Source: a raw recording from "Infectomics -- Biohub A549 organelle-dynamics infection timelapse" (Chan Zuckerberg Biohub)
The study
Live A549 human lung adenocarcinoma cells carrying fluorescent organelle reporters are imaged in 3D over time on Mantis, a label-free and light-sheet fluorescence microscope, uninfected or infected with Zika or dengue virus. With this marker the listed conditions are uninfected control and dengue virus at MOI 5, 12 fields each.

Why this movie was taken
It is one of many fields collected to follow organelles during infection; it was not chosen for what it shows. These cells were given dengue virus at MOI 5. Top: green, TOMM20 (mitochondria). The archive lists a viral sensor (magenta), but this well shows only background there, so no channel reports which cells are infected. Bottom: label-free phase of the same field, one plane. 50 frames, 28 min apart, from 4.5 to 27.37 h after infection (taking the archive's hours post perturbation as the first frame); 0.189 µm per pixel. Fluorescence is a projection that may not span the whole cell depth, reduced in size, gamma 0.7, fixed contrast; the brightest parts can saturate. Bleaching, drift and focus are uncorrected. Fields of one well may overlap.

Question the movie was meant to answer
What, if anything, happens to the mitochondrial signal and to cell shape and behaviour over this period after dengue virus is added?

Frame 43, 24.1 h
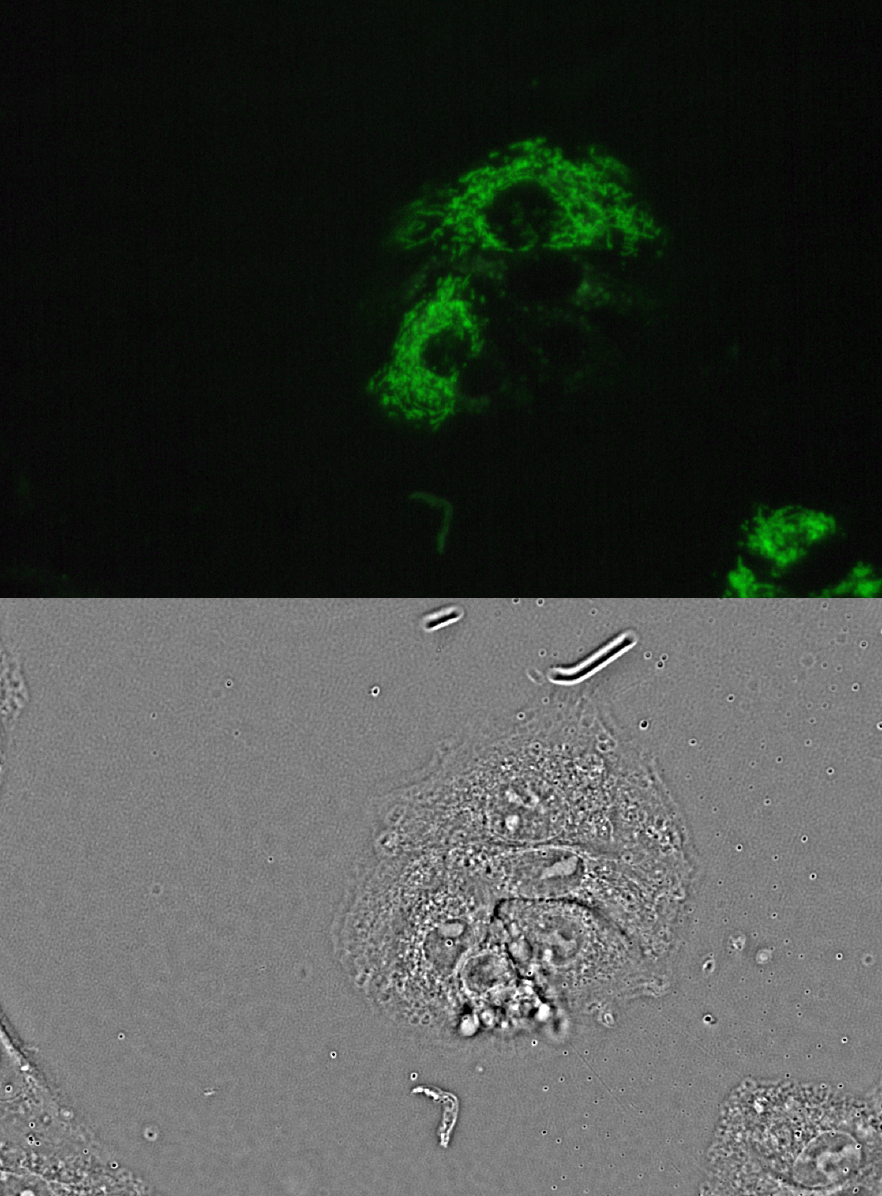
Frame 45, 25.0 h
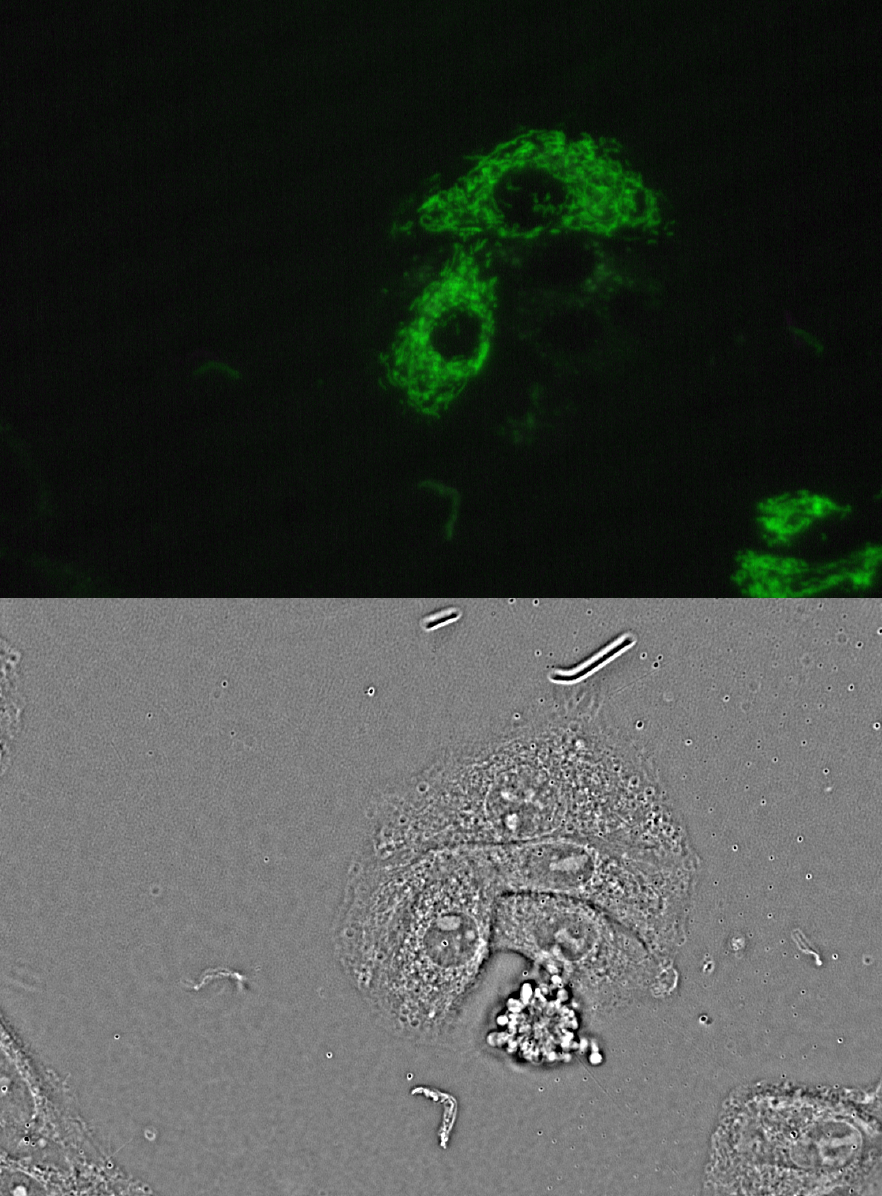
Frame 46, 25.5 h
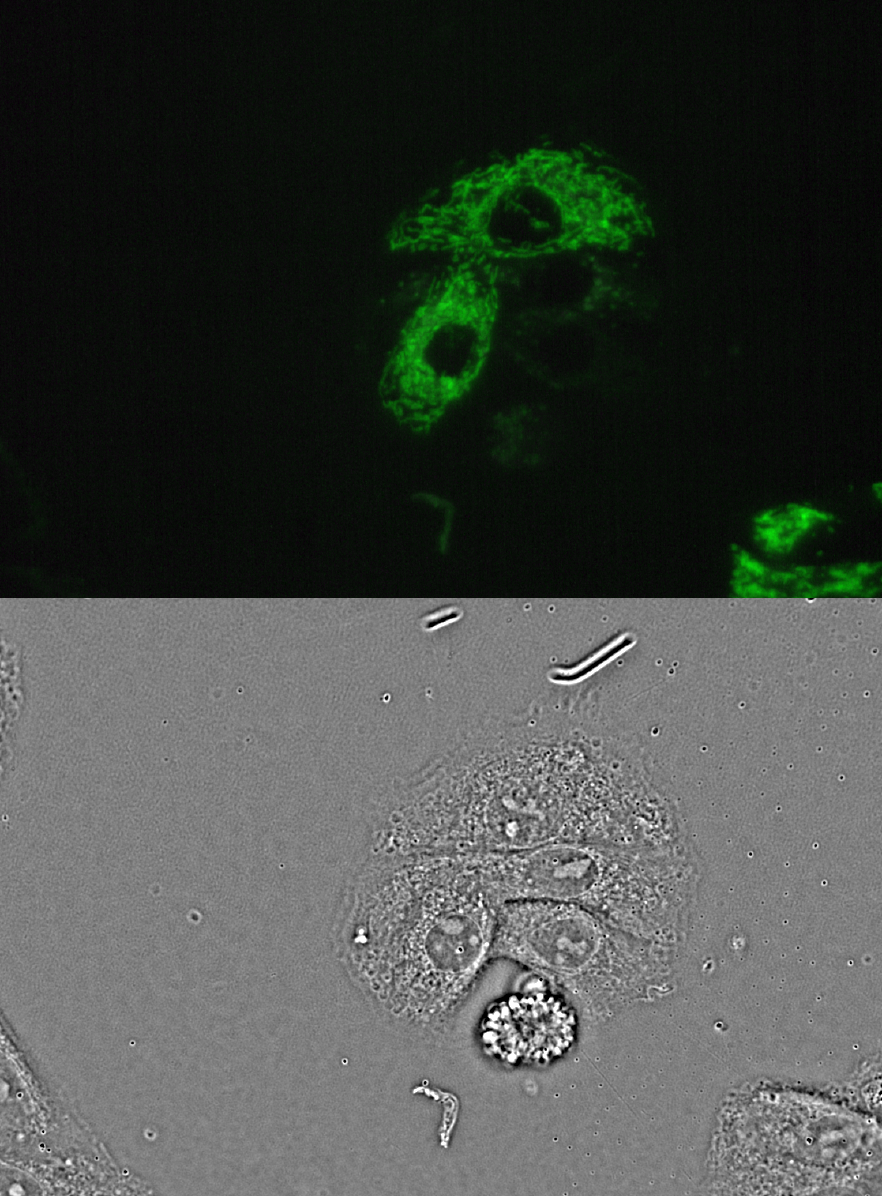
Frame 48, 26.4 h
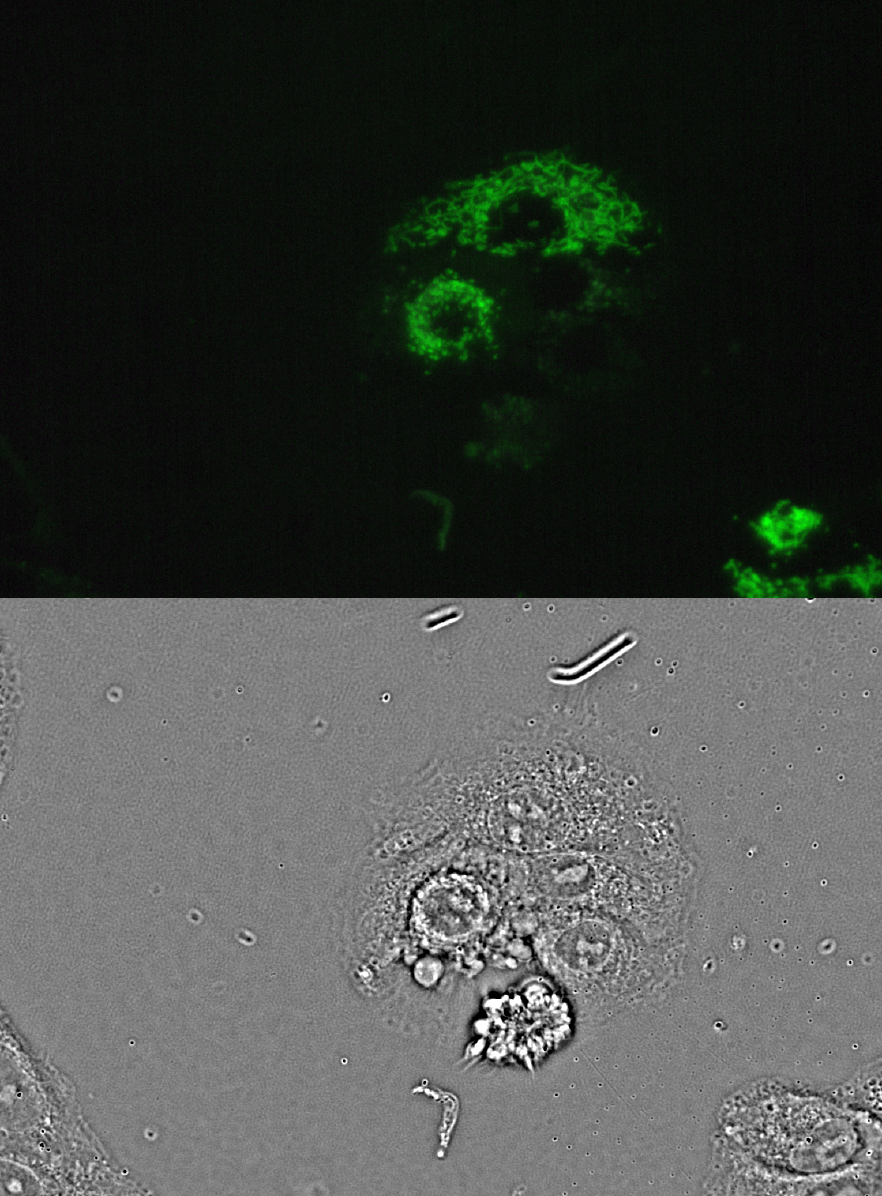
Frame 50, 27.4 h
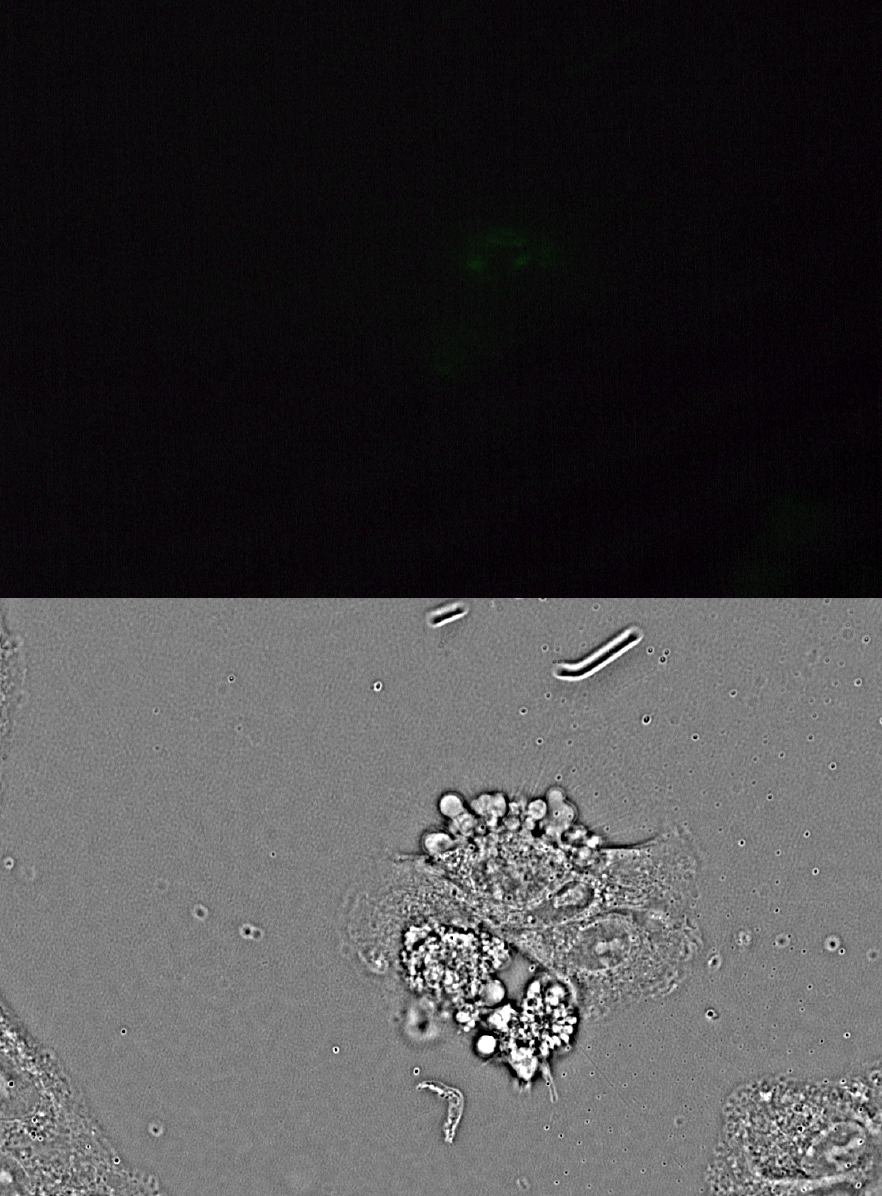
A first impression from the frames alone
Death passes through touching cells in sequence but skips two equally close cells. Seen: the lower dim cell collapses into blebs at 24.1 h, the bright neighbour by 26.4 h and the upper bright cell by 27.4 h. The inner dim cell and the first cell's sister also border the opening gap, yet stay spread. Notes compare this with two uninfected fields that show no lasting collapse, while other dengue fields do. Inference: the spatial order suggests either local spread of infection or a death signal to which only some neighbours respond. A particular twist is that the second and third to die are the two strong reporter expressors, so reporter load or extra phototoxicity could set susceptibility. With three deaths, chance is not excluded.

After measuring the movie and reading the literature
Three cells die in turn, spread not shown
In a five-cell cluster given dengue virus, three cells die within about three and a half hours, but there is no evidence that one death triggers the next, and two touching cells also died within half an hour of each other in an uninfected well.

What could not be tested comes first. No channel marks infection or death mode, only six of 24 fields were seen, and live cells were not mapped. So the cause of these deaths is open.

The cells form an isolated five-cell island in a well given dengue virus; two carry strong TOMM20 reporter and three are dim. Three of the five die: the lower dim cell blebs at 24.1 h, its bright left neighbour at 26.4 h, and the upper bright cell at 27.4 h, the last frame. They shrink and bleb, which resembles apoptosis.

Two words in the title go too far. 'Touching' fits the first pair. Between the second and third cells lies an arm of the surviving inner cell, visible by its dim mitochondria. Their bright mitochondria come about 1 µm apart and once merge in the projection, so contact is not excluded. 'Skips' depends on when filming stopped, under half an hour after the last death. The first cell's sister (division at frames 11-12) had outlived it by seven frames, against a five-frame lag to the next death. Projection and the single phase plane can hide contacts, but cannot produce the deaths. The green loss in the final frame is an acquisition fault shared with other fields, one uninfected.

I scored 21 deaths by eye in four dengue fields and 2 in two uninfected fields. Shuffling times within dengue fields gave about as many close pairs as observed (9.6 against 10, p=0.53). An ideal synthetic chain was always recovered, but a weak one could be missed, and this island adds almost no information to the test. In five cells, 24-46 of 60 possible orders look like spread. Against fully independent deaths, dead cells lie nearer one another than random points (p=0.008, crude mask); that permits patches of infection or susceptibility without transmission. In one of two uninfected fields, two adjoining dim cells die 28 min apart: a single pair, but enough to show virus is not required.

Reporter load is a poor predictor. Both bright island cells die, but the first death is dim, the lower-right bright cells stay spread, both control deaths are dim, and another B2 patch runs dim, dim, bright. Of 21 dengue-field deaths, 11 sit at or below the 40th percentile of local green.

The best account is deaths without a passing signal, arranged by chance or by patchy infection. The record has no paper. The nearest opened work shows contact spread for ferroptosis and not for optogenetic apoptosis; another links mitochondrial content and sisterhood to death under TRAIL. Nothing new is established.

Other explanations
1. Shared susceptibility or local patches of infection, without transmission between dying cells. About 28%. For: spatial clustering, p=0.008. Against: sisters S1 and S2 have different fates so far; untestable in B2 without an infection marker.

2. A death signal or lytic spread through contacts. About 7%. For: S1-L adjacency, L-U mitochondria at times about 1 µm apart, literature precedent for ferroptosis. Against: no pooled time order; a survivor's arm lies between L and U; blebbed, shrunken, apoptosis-like morphology, and in the ferroptosis paper optogenetic apoptosis did not kill neighbours. Not excluded for this island.

3. Reporter load or phototoxicity makes bright cells die. About 5%. For: both bright cells of the island die (2 of 2) against 1 of 3 dim ones; some deaths elsewhere are in very bright cells (percentiles 94 and 94). Against: the first death is dim; the bright cells at lower right stay spread in phase to frame 50, though the mitochondria of one look condensed at 49; a B2 patch runs dim, dim, bright; both control deaths are dim; 11 of 21 dengue-field deaths sit at or below the 40th percentile of local green. No bright-cell death was seen in two control fields with many bright cells. The disk measure is approximate and under-reads U.

4. Imaging artefact. The frame-50 dimming is one; the deaths, seen in phase over successive frames or, for U, in one frame, are not. Under 1%.

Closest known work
Nearest opened: PMC11947162 (passages). Ferroptosis spreads to neighbouring cells through membrane contacts; optogenetic apoptosis does not. Same: neighbour deaths followed live. Differs: triggered ferroptosis in HeLa, no virus; here no contact order was detectable. Left as new: nothing established; only an untested hint of spatial patches of death in dengue-exposed A549.

PMC5785974 (opened at passages): under TRAIL, HeLa cells with more mitochondria are more prone to die, and most sister cells share fate and death time. Same: mitochondrial signal and sister fate related to death. Differs: dye-measured mass, not a TOMM20 reporter; one sister pair here differs so far.

PMC9640912 (opened at passages): single-cell live imaging of dengue in U2OS; the reporter moves from about 8 h and reaches half-maximum at about 14 h. Compatible with infection well before 24 h; the passages read do not report neighbour deaths.

Not opened, abstract only: PMC5618009, flaviviruses including dengue activate or suppress apoptosis; PMC2045667, unfolded protein response in dengue-infected A549; PMC5156923, HCV kills infected and bystander hepatoma cells.

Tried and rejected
- Automated phase-texture detection of dead cells: also flagged mitotic and rounded cells and debris, so used only as a lead; deaths were then scored by eye, unblinded.
- Knox space-time test: no excess; detects a synthetic ideal chain, but carries little information from the main field.
- Reporter brightness as predictor: no consistent direction.
- Frame-50 fluorescence loss as a death sign: rejected, it occurs across fields including an uninfected one.
- Opening a third control field: limit reached.
- No calls were left for a live-cell random-labelling test.

